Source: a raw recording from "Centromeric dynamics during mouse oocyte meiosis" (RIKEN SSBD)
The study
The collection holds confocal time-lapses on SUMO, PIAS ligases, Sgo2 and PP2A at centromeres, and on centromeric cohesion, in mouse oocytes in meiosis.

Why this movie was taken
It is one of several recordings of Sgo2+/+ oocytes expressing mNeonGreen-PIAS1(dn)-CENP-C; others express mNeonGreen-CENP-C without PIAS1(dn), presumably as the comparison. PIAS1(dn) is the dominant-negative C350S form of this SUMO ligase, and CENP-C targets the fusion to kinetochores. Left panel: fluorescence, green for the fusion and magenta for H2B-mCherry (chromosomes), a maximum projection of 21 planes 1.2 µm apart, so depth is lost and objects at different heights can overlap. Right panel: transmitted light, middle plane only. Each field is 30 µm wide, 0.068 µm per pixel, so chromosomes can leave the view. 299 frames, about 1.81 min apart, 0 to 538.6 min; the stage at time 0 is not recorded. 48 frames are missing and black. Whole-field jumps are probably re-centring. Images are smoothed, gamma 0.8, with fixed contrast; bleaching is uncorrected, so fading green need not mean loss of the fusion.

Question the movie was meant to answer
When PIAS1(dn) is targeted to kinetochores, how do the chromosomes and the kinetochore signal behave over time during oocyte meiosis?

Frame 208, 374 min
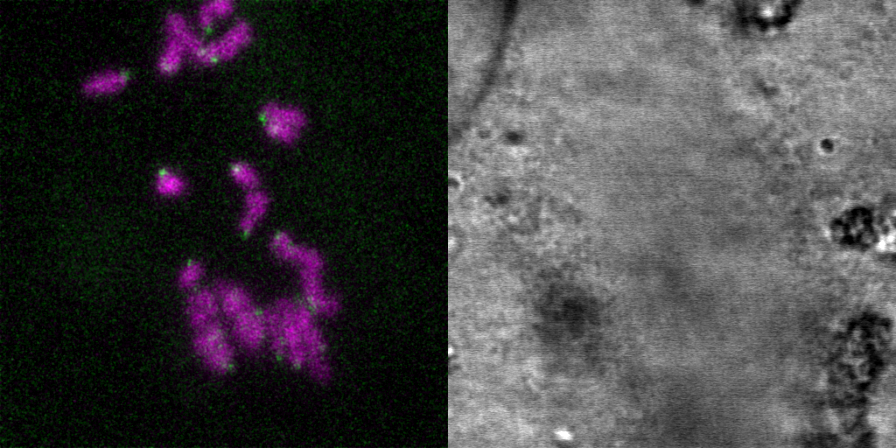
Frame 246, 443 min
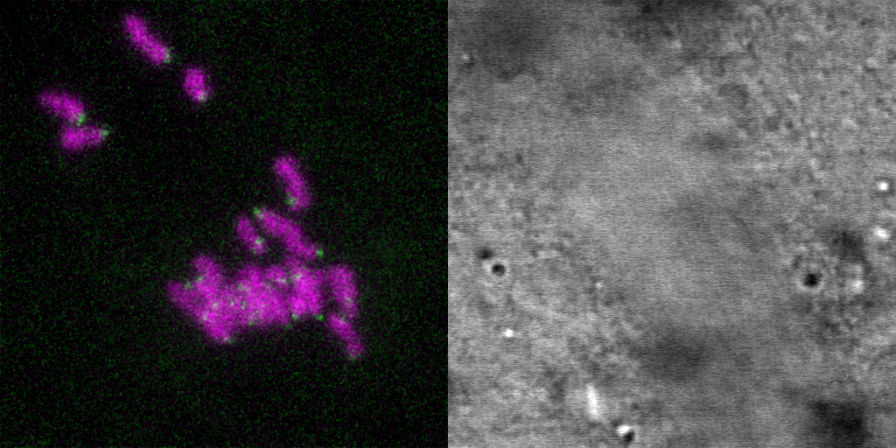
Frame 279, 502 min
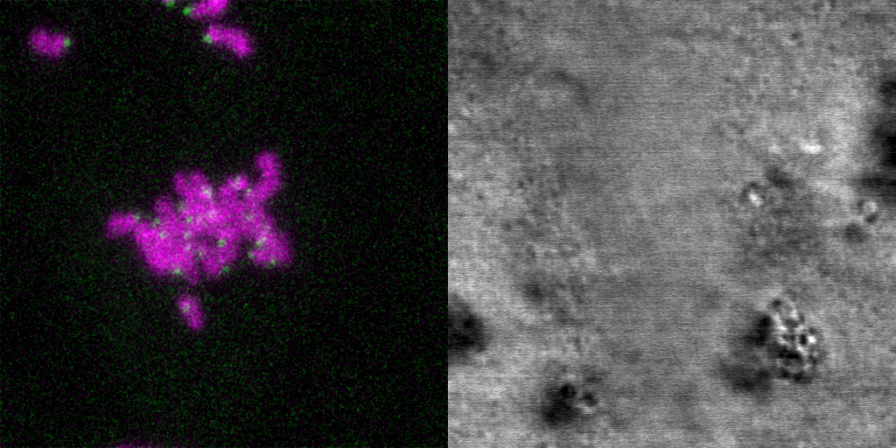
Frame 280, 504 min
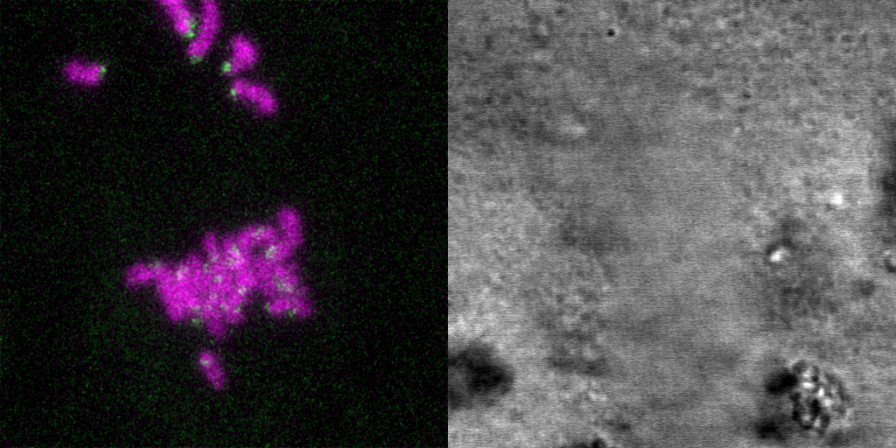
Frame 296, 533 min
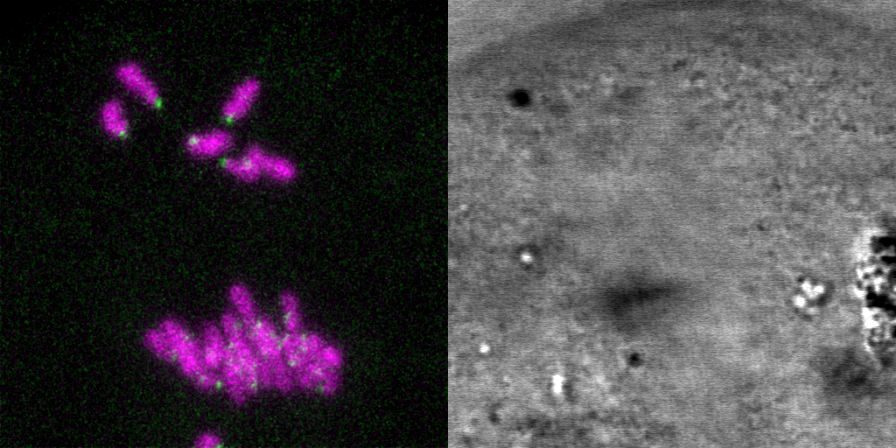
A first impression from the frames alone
Pairs of rods joined tip to tip with kinetochores on the two outer ends. Seen: at 374 min two rods meet end to end with foci at the far ends; at 443 min one elongated body has foci at opposite ends about 5 µm apart; at 486 min two rods lie end to end with foci facing opposite ways, and by 488 min they have parted. Known: in a normal telocentric dyad the joined centromeres sit together, so this shape is the reverse of the expected one; PIAS-family SUMO ligases have been linked to topoisomerase II and decatenation in other systems. Inference: sisters whose centromeres have parted may stay linked at their distal arms by residual arm cohesin or tangled DNA, stretch like a small bivalent, then snap apart. Persisting homologue links or chance contacts would look similar.

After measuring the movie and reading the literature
Brief tip-to-tip contacts between separated chromatids
In one mouse egg cell whose chromosome halves came apart too early, two halves were seen end to end with their pulling points outward in three episodes, and in two of the three they can be followed back to separate positions just before, so a leftover link between sisters is not supported.

What could not be tested comes first: there are no single planes, no sister labels and no control at the same stage. The maximum projection alone could make two rods at different depths look joined. I use 'artefact' in the sense of chance contact or projection overlap read as a link; the two cannot be told apart here.

The oocyte divides at about 119-123 min. By about 220-240 min its dyads have begun to split, and by about 300 min most isolated rods carry one kinetochore focus. This is premature loss of sister cohesion.

The first reader saw rods meeting arm tip to arm tip with kinetochores outward. All three figures are real: frame 208 (4.9 µm body, foci at both ends), frame 246 (foci about 5.1 µm apart) and frames 269-270.

A leftover distal link predicts that the tips are together before each figure. In 2 of 3 they are not. In A, the upper rod is separate in all five readable frames before contact, with a background-level gap and tips about 5 µm apart at 203; the rods first touch kinetochore to kinetochore. In C, the second rod's tail lies at the long rod's kinetochore end, tips about 3 µm apart, before the rods slide into the tip-to-tip pose. Projection only shortens distances, so these separations are real. B is unresolved: its H2B is unbroken and its partner comes from the band.

A link also predicts that distal ends lie near each other unusually often. Among 37 close but separate rod pairs, the nearest ends are never both distal; in L5 it is 3 of 13, about the random quarter. Frames are correlated, and touching pairs are left out.

Some results do not help this reading. At 202 the lower rod of A is already end to end with a rod at the band, foci outward, and that pair could not be traced. It does show one rod making this shape with two partners, which fits chance better than a sister bond, but it is not proof. The two-focus census (5 of 73) caught A and missed B and C, so it is a poor count. The movement test was null and uncontrolled.

The nearest paper opened, PMC9858517, already shows free single chromatids scattering and realigning in mouse eggs. What remains is a description, in one oocyte, of brief contacts whose cause is untested. The source paper was not found. Verdict: figures confirmed, 3 of 3; distal linkage not supported, with 2 of 3 traced cases against it and one undecided.

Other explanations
1) Residual distal arm cohesin or tangled DNA between sisters, stretched then snapped, about 5%. For: unbroken H2B in B; parting within 1-2 frames; the untraced pair at 202. Against: A and C come together rather than stay together; 0 of 37 near pairs are distal-distal. A thread without visible H2B is not excluded.
2) Overlap at different depths with no contact: a sub-case of the favoured explanation that cannot be told from true contact without z-planes.
3) Persistent homologue link, about 2%. Against: anaphase I had happened at about 119-123 min, and rods in A and C carry one focus each before and after.
4) B as one bent chromatid plus a neighbour's focus, about 3%. Against: a separate rod is seen by 248.

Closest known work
Nearest opened: PMC9858517 (passages): partial Rec8 loss in metaphase II mouse eggs gives single chromatids that separate, scatter and often realign at the equator. Same: single chromatids leaving and rejoining the band. Differs: Rec8 degradation and actin; no end-out pairs in the passages read. What is left as new: only the description of brief end-out contacts, with no mechanism.
PMC8629431 (passages): chromosomes lacking centromeric Rec8 become single chromatids after meiosis I. Differs: TEV cleavage; no tip-to-tip pairs in the passages read.
PMC4791431 (passages): Rec8 TEV cleavage turns bivalents into chromatids. Differs: meiosis I.
PMC11876576 (passages): Peromyscus oocyte sisters held at a chromosome end away from the kinetochore; resembles the proposed link but depends on an extra satellite block.
PMC1762334 (not opened; abstract): human PIAS-gamma is needed for sister separation even when cohesin is removed; mitosis, different ligase.

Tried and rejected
Kinetochore-first movement of single rods: null (main -0.01, n=55; L5 -0.17, n=18), no positive control, uninformative. Early candidate for a stretched sister pair at 131-133: has three foci and forms from bodies separate at 130, rejected. Two-focus census as a full count: rejected, because it catches A but misses B and C. Controls as comparison: none reaches the stage.

